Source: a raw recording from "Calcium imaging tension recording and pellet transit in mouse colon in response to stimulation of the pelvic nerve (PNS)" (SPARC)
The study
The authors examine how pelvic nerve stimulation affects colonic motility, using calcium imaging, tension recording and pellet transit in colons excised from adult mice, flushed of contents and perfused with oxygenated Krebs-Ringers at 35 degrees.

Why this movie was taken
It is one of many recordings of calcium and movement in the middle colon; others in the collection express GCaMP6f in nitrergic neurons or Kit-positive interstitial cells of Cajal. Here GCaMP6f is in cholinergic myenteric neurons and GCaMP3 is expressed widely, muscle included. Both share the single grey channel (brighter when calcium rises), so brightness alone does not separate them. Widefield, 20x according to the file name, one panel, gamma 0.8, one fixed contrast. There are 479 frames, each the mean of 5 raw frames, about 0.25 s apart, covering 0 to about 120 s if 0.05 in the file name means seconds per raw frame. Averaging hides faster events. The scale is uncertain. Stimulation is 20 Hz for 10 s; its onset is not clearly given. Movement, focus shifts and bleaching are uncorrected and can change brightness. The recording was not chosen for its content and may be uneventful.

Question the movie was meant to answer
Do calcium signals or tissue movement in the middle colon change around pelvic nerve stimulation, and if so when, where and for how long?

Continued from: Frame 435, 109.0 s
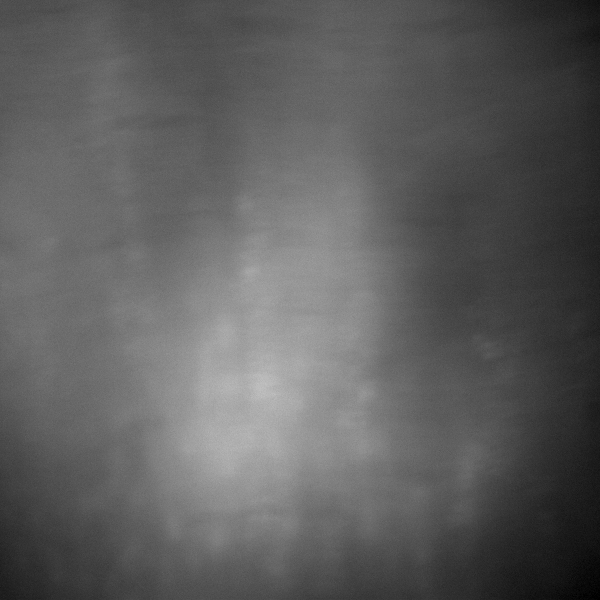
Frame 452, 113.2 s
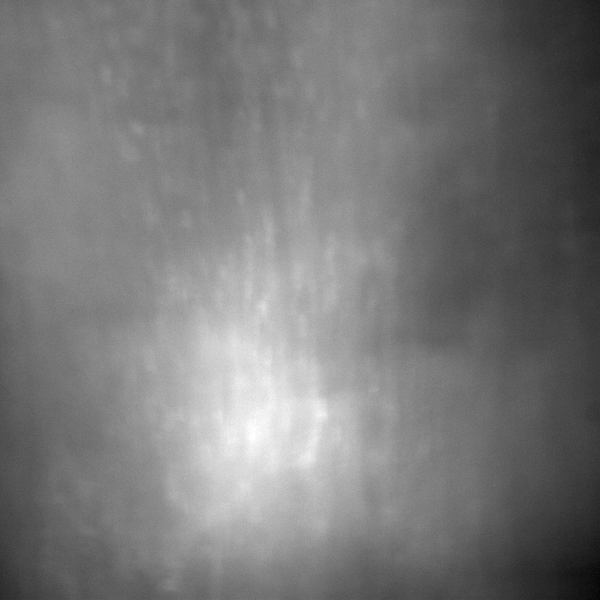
This contraction repeats the opening of the earlier one: a neighbouring segment probably pulls this one along the gut, then circular muscle here activates more strongly as the pull ends. The pull slows to a stop by about 110.5 s, with one soma beside the glow easing to a halt. A bright cell near the right margin then drifts along its chain and creeps back across the chains until about 112.5 s.

Chain-parallel streaks at 110.5 s coincide with somata elongated the same way, so smear contributes. Field-wide fluorescence meanwhile steps up and down together in distant regions, with peaks at about 109.2, 110.0, 110.7, 111.7, 112.5 and 113.2 s, or about 1.2 per second, and climbs to roughly 40% above rest at the last. Fine streaks sharpen from 111.7 s while upper-left somata move mostly across the chains, so smear explains these streaks poorly. Pulsed circular muscle calcium is more likely, although refocusing and wall curvature may add brightness.

The strengthening after the pull could mean that a contraction is propagating into the field. Few somata stand out outside the glow, and muscle signal masks those within, so neuronal recruitment in this contraction remains unproven.

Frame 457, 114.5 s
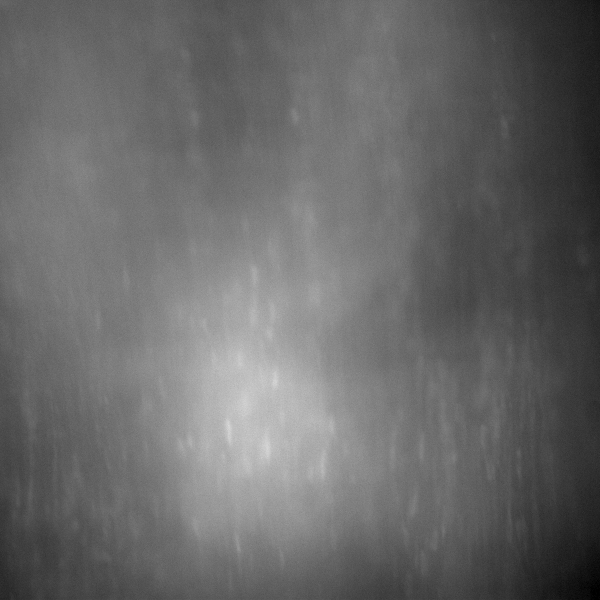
The contraction passes its peak, and the active layer resolves into many separate cells before its signal falls. Between 113.2 and 113.5 s, short spindles aligned with the ganglia appear across most of the field. They hardly shift from 113.5 to 113.7 s and tilt at slightly different angles, so smear does not explain their shape. They are probably circular muscle cells or intramuscular interstitial cells of Cajal, though some brighter ones could be neurons squeezed within narrowed ganglia. Their abrupt, field-wide appearance fits the wall rising into focus better than simultaneous firing.

Field-wide fluorescence pulses once more at 114.0 s. By 114.5 s it has dropped widely and the central spindles fade while drifting only slightly along the chains. The falling side of a muscle calcium pulse is likely. However, streaks in the lower right remain clear while the centre softens, so tilt and focus contribute. Selective neuronal activity cannot be separated from muscle here, so neuronal recruitment in this contraction remains unproven.

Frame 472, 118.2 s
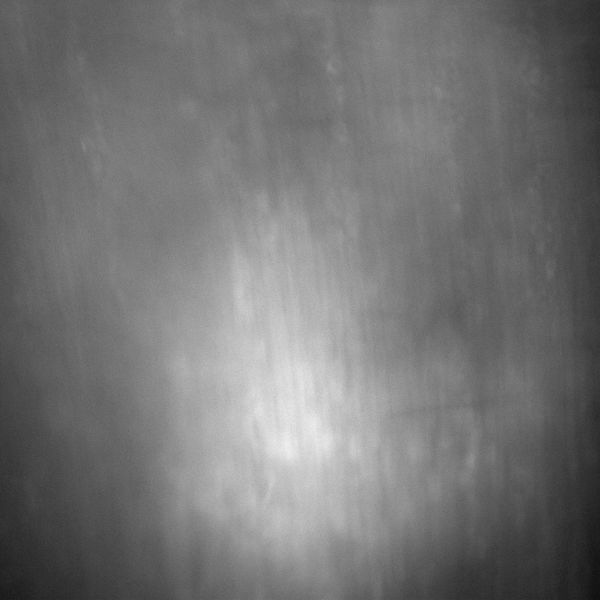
The contraction lets go, and as the wall returns, circular muscle probably becomes active again. The central spindles vanish by 115.0 s and almost all cell detail is gone by 115.7 s, yet the central glow persists, so defocus explains much of the lost detail. Field-wide fluorescence stays about 15–20% above rest, with weaker pulses at 115.0, 115.7 and 116.7 s. From 115.0 s, two neighbouring chains travel together opposite to the pull, crossing over a fifth of the field. They move fastest around 115.7–116.5 s, then slow, as expected of elastic recoil or relaxation of the neighbouring segment.

Diffuse signal then climbs from 117.5 s, and by 118.2 s fine chain-parallel fibres fill the glow and reach beyond it. A ring-shaped soma stays compact, so smear explains these poorly. Renewed circular muscle calcium is likely, perhaps another rhythmic burst, although refocusing contributes. The reappearing somata are modest, with no shared brightening, so neuronal recruitment in this contraction remains unproven.

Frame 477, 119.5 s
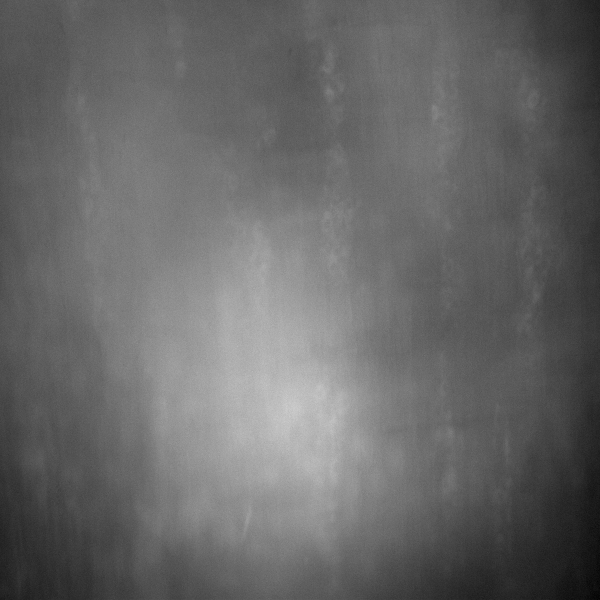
The burst of probable circular muscle calcium ends as this contraction finishes relaxing. The chain-parallel fibres blur almost at once, between 118.2 and 118.5 s, while the diffuse signal falls more gradually through 119.5 s, including outside the glow's core. Focus can explain the lost fibre detail. The slower, broad dimming fits falling calcium better, making the rise about 1–2 s long, although wall flattening could contribute.

The wall shifts slightly, by about a twentieth of the field, mainly along the chains. Ring-shaped somata sharpen in several ganglia from about 119.0 s, so the plexus is returning to focus as the muscle layer leaves it. Two somata in neighbouring chains stand out modestly, but their appearance with that focus change is not evidence of shared firing.

Over the recording, one motor complex runs from about 33 to 64 s, with ganglion-wide neuronal brightening clearest at 42 s, and another begins at about 104–108 s without readable neurons. The first follows the 30 s stimulus time of the published protocol (PMC11937701) by a few seconds; the second is too late to be tied to it.

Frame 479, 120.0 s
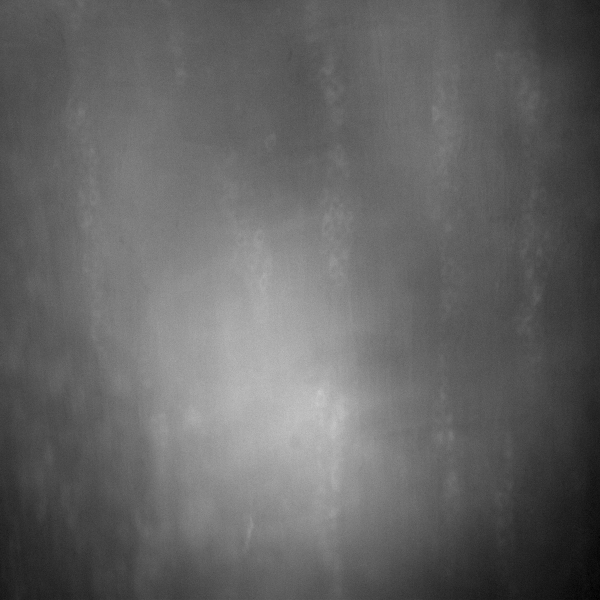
The colon wall is settling after the contraction, and nothing new starts before the recording ends. The sheet creeps only about a fiftieth of the field along its chains, in the left and lower tissue, and less on the right, so the last recoil is slightly uneven. Diffuse signal keeps easing within the glow and the remaining chain-parallel streaks soften, consistent with circular muscle calcium still falling, though focus contributes.

Ring-shaped somata become clearer in the left chain and in ganglia in and above the glow, while some in the upper right chains soften. This opposite change fits a gentle tilt bringing different parts of the plexus into focus, not neurons switching on and off. A soma in the upper central chain that stood out at 119.5 s is less distinct now, but its ganglion blurs with it, so its activity is unclear. No ganglion brightens as a group, so the cholinergic plexus looks no more active than before the first contraction.

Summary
The myenteric plexus links extrinsic nerves to gut muscle: cholinergic motor neurons excite it, nitrergic neurons relax it, and interstitial cells help pace it. Ganglia here form chains, probably circumferential.

From 0 to 33 s, muscle fluorescence and the wall cycle about every 6 s, like the myogenic phasic contractions of similar preparations (PMC11937701), while single neurons fire independently. At about 33 s a motor complex begins. The segment is pulled across the chains until 38 s, swept back past its resting position by 42 s, and pulled again at 42–46 and 53–58 s. Muscle fluorescence rises first at 37–39 s (about 1.4 times rest), then from 44 s to about 1.8 times rest at 49 s, returning to rest by 58.5 s. Cholinergic ganglia brighten together, clearest at 41–42.4 s, and many somata are still bright at 50–53 s. Relaxation and a dimmer, quiet phase follow, and the 6 s rhythm returns. A second contraction starts at 104–108 s with buckling, then drag; muscle signal pulses until about 118 s. By 120 s the plexus is refocusing near its starting position. Focus, tilt and the fixed glow limit absolute calcium readings.

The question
Yes: both movement and calcium change strongly, and probably because of the stimulus. The movie carries no stimulus marker. The published protocol for this preparation stimulates the pelvic nerve for 10 s from 30 s (PMC11937701), and three other cholinergic recordings in the dataset begin large movements at about 33–36 s, then brighten similarly. On that timing, movement starts about 3 s after stimulus onset and the strong pulls last about 25 s; muscle calcium is raised at about 37–39 and 44–58 s across the whole field, and ganglion-wide neuronal brightening is readable from about 40 s. Neurons cannot be read at about 34–39 s, so their onset is unknown; no shared response appears at 30–33 s. A pelvic cause is likely but not proven without an unstimulated recording. The second contraction is probably not time-locked to the stimulus: among the other three recordings, late movements begin at different times in two and are nearly absent in one.

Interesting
1. Cholinergic neurons brighten in every ganglion in view at about 42 s: 93 or so somata exceed a level that 8–17 reached at rest, and the same central-left ganglion is about five times brighter above its background. High confidence in shared activation; its onset is lost in movement. Test: motion-tracked imaging with a calcium-insensitive reference, and hexamethonium.

2. Muscle fluorescence pulses almost in phase across the field, about 1.6 times a second at 44–50 s, slowing to about one per second by 52–57 s, and about 1.2 per second at 107–116 s. It is absent at rest and in a nitrergic-only recording that moves comparably. Cholinergic neurons in similar tissue oscillate at about 1.9 Hz during contractions (PMC11937701), so nerves may pace the muscle. Moderate to high confidence, though the rate nears the sampling limit. Test: faster imaging of neurons and muscle together, with tetrodotoxin.

3. The segment overshoots its resting position at 42 s, so it is drawn first one way and then the other, rather than simply recoiling. A distal contraction followed by one arriving from the other side could do this. Moderate confidence. Test: wide-field motion mapping with the anal end marked. At 120.0 s the chains are also about a sixth closer together than at 0.0 s, which could mean residual longitudinal tone, or tilt.

